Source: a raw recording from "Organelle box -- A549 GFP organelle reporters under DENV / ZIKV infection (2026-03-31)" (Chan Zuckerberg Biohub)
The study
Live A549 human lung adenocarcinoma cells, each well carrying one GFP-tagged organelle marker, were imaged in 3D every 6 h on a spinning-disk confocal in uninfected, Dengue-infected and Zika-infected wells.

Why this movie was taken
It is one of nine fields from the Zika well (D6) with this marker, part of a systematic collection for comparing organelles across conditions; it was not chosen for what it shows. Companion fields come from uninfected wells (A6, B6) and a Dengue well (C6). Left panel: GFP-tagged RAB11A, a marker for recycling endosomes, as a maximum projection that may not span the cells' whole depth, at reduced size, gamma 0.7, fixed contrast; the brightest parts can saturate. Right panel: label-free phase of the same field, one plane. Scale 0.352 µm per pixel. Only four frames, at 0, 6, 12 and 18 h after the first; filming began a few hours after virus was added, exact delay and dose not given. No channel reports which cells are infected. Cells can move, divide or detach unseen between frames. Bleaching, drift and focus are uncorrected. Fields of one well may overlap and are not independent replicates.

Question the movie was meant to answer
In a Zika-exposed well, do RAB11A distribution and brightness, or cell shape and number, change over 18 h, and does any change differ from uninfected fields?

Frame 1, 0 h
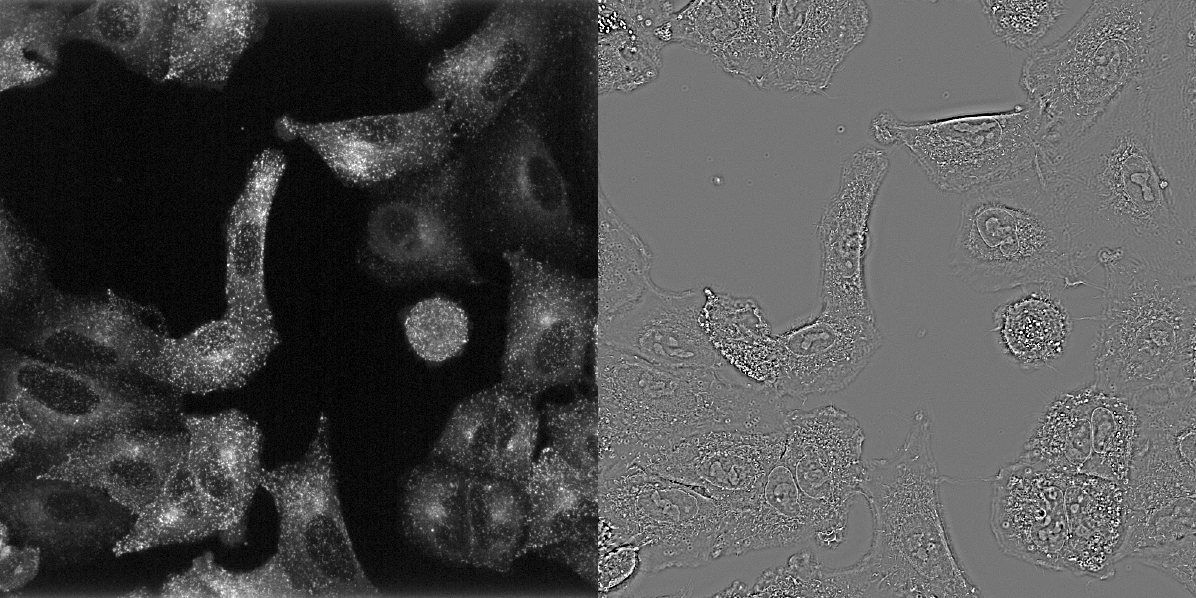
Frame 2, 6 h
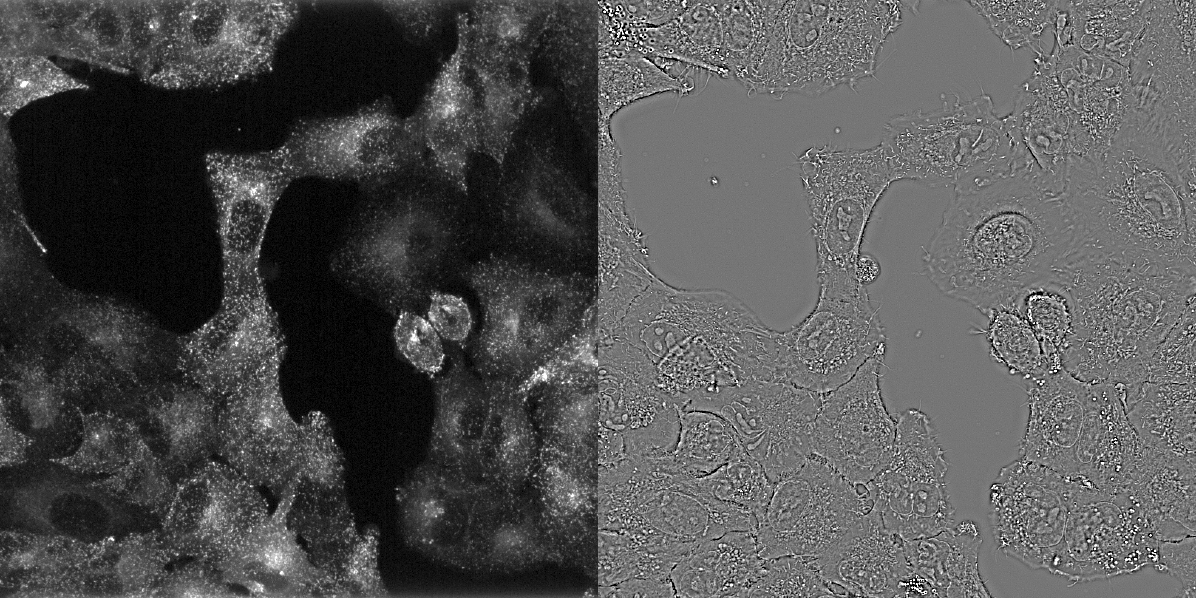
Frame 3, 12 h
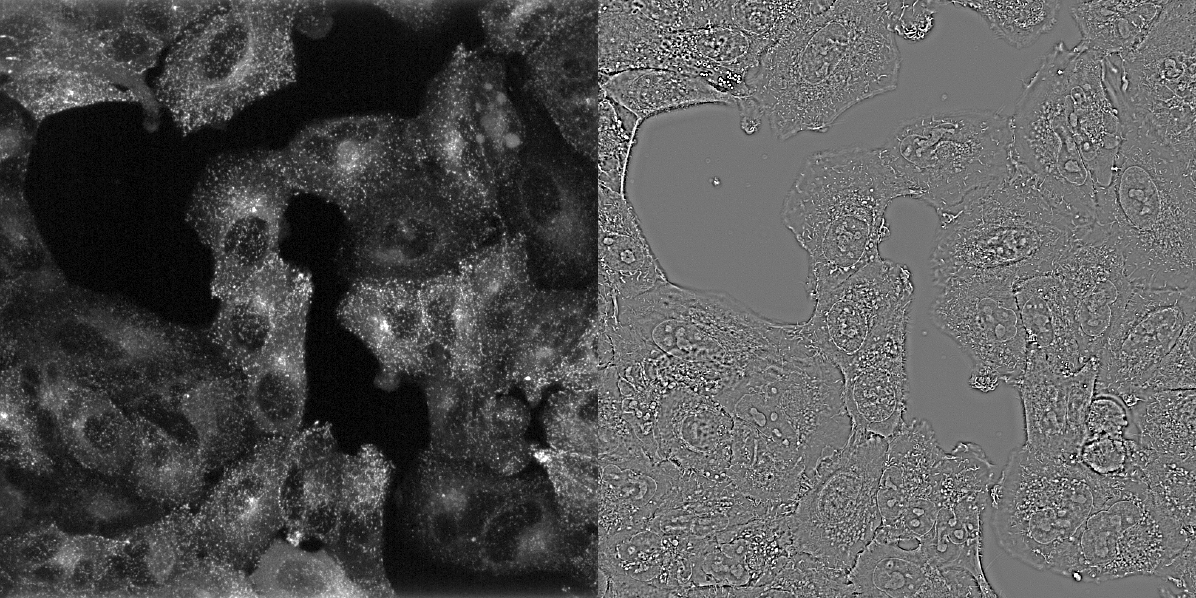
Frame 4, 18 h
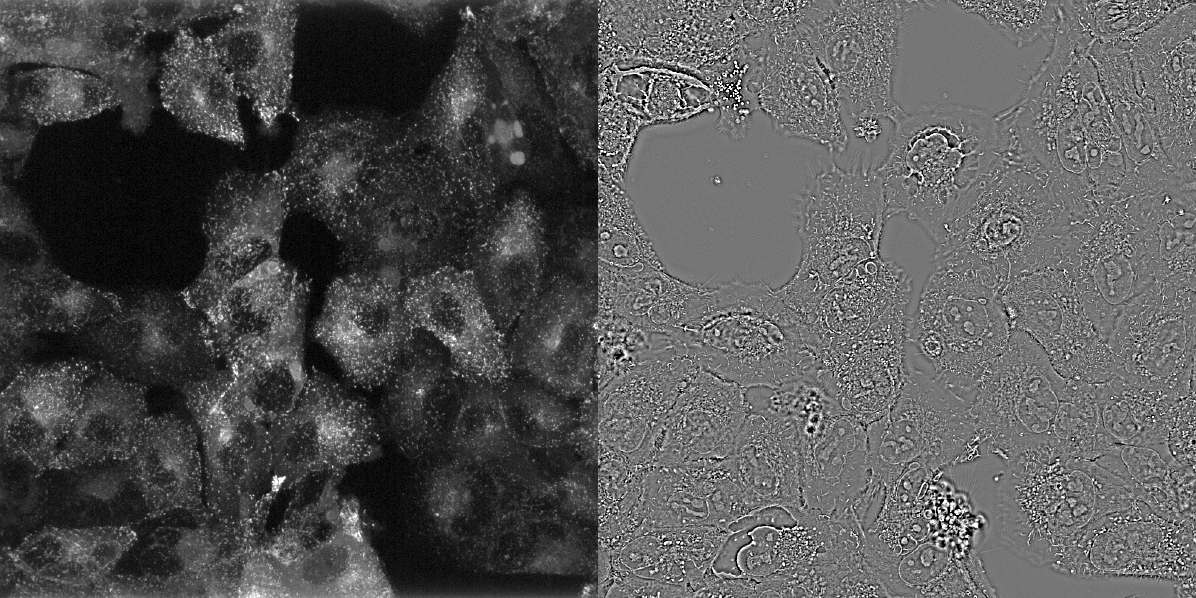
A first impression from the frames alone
Smooth, filled RAB11A-GFP bodies that persist for 6 h and then appear in more cells. Seen: one cell holds several evenly filled RAB11A bodies at 12 h, far larger than ordinary puncta, and still has them at 18 h, when similar bodies lie in other cells. Known: a swollen recycling endosome should usually show a RAB11A rim around an unlabelled lumen, because RAB11A sits on the cytosolic face of the membrane. Inference: even filling fits trapped cytosol, a protein-rich condensate or aggregate, or packed small vesicles better than a simple vacuole. The companion notes report such bodies in two other Zika-well fields but not in two uninfected fields. Marker overexpression remains a rival explanation.

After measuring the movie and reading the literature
Smooth glowing bodies in late Zika-well cells
In two of three fields checked from one Zika-exposed well, some cells at 12 and 18 hours contain smooth bodies about 3–5 µm wide, evenly filled with the green RAB11A marker; none was scored as definite in two uninfected fields and one Dengue field, but what the bodies are, and whether the virus causes them, was not tested.

Not tested, and needed before any cause is claimed: z-stacks, photobleaching, membrane and infection markers, an unlabelled line, the other organelle wells and a second Zika well. None is available here.

What is seen is solid. In the upper-right cell no body is present at 0 or 6 h; about five smooth bodies lie around a diffuse RAB11A patch, among nuclear lobes, at 12 h and four to five at 18 h. The largest is about 4.6–4.9 µm wide and three to five times brighter than its surroundings, and the phase image shows a smooth counterpart. Its profile matches a simulated filled sphere and not a hollow shell, so the first reader was right that a simple swollen endosome does not fit. Similar bodies lie in other cells at 18 h, though two pale ones have no clear phase outline.

In partly blind scoring, 12 of 12 firm calls among 202 candidates were Zika at 12–18 h. They represent only about six cells in two of three Zika fields, against none in three other fields, all Zika fields from one well. Automatic counts did not separate conditions. This is an association with a well, not a demonstrated effect of virus.

Could the projection have made it? A maximum projection can place an overlying bleb inside a cell and make a tall body look bright over a thin one. It would not by itself make the smooth counterpart in single-plane phase, which was seen for the largest body but not for all. An internal body and an overlying bleb therefore remain unresolved, and concentration of RAB11A is not shown.

My leading inference, at about 40%, is organelle-poor cytoplasm pockets containing diffuse RAB11A-GFP in cells undergoing late cytopathy. In ZIKV_4 body brightness follows the surroundings (Spearman 0.62, n=18), but over all 24 bodies this is 0.40 (p=0.05), and the six main-field bodies show no such trend: the brightest sit in the dimmest surroundings. Engulfed or overlying blebs, which look equally even in uninfected fields, and condensates are serious rivals.

The record reports nothing on this. The nearest paper opened, PMC10754076 (passages only), shows flavivirus gathering ER beside the nucleus. What is left as new is the description of filled RAB11A bodies; late vacuolization seen in the same field makes a non-specific explanation plausible and limits the interest.

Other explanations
(1) Blebs or apoptotic fragments engulfed by or lying on cells, about 25%. For: free blebs in uninfected fields have the same pale even fill; dying cells are present in Zika fields; the main-field bodies do not follow host brightness. Against: host-linked brightness in ZIKV_4; the largest main-field body lacks coarse granular phase contrast. Not excluded without z. (2) RAB11A-rich condensate or aggregate, including from marker overexpression, about 15–20%. For: smooth, round, up to about seven times brighter than surroundings. Against: closed phase rims on some, elongated or polygonal shapes. (3) Packed small vesicles or membrane whorls, about 10%. For: nested rings in a few; the cell's central RAB11A patch is equally smooth. (4) Nuclear fragments flooded with cytosol, about 5–10%. For: multi-lobed nucleus. Against: lobes with nucleoli stay GFP-dark and bodies show no nucleoli. (5) Simple hollow swollen endosome, under 5%: profiles do not match the simulated shell, though several ZIKV_4 bodies have a slight rim (0.31 centre, 0.36 near edge). (6) Autofluorescence: no unlabelled line; untested. (7) Difference of this well (handling, subclone, density) rather than virus: cuts across all of these and is not excluded with one Zika well.

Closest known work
Nearest paper opened: PMC10754076 (keyword passages only). Same: flavivirus remodels host membrane into perinuclear compartments, seen live. Differs: the compartments are ER clusters; the passages returned did not mention Rab11, recycling endosomes or vacuoles. Left as new: filled RAB11A-GFP bodies in Zika-well A549 cells, as a description only. Not opened, abstract only: PMC8435300 (EM tomography of Zika factories of deranged ER, cytosol outside looks normal), PMC7708840 (Zika-induced dense ER matrices), PMC13517270 (Zika NS3 compartment beside the nucleus), PMC9124743 (coronavirus and Rab11 endosomes, different virus), PMC4018392 (tick-borne flavivirus vacuolization with rough-ER dilatation, not filled bodies). Nine searches of open-access titles and abstracts cannot establish absence from print.

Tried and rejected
Automatic blob counts did not separate conditions (contrast/sd above 2, frame 4: main 9, ZIKV_7 14, ZIKV_4 12, uninfected2_8 10, uninfected1_7 8, Dengue 4). A smooth-bright texture mask gave, at frame 4, main 9, ZIKV_7 2, ZIKV_4 6, uninfected2_8 1, uninfected1_7 4, Dengue 2, but on inspection most hits were edges, diffuse cytosol or blebs and most visible bodies were missed, so it is not used either way. Saturation or a global brightening as cause: rejected. A third uninfected field could not be opened (limit reached).

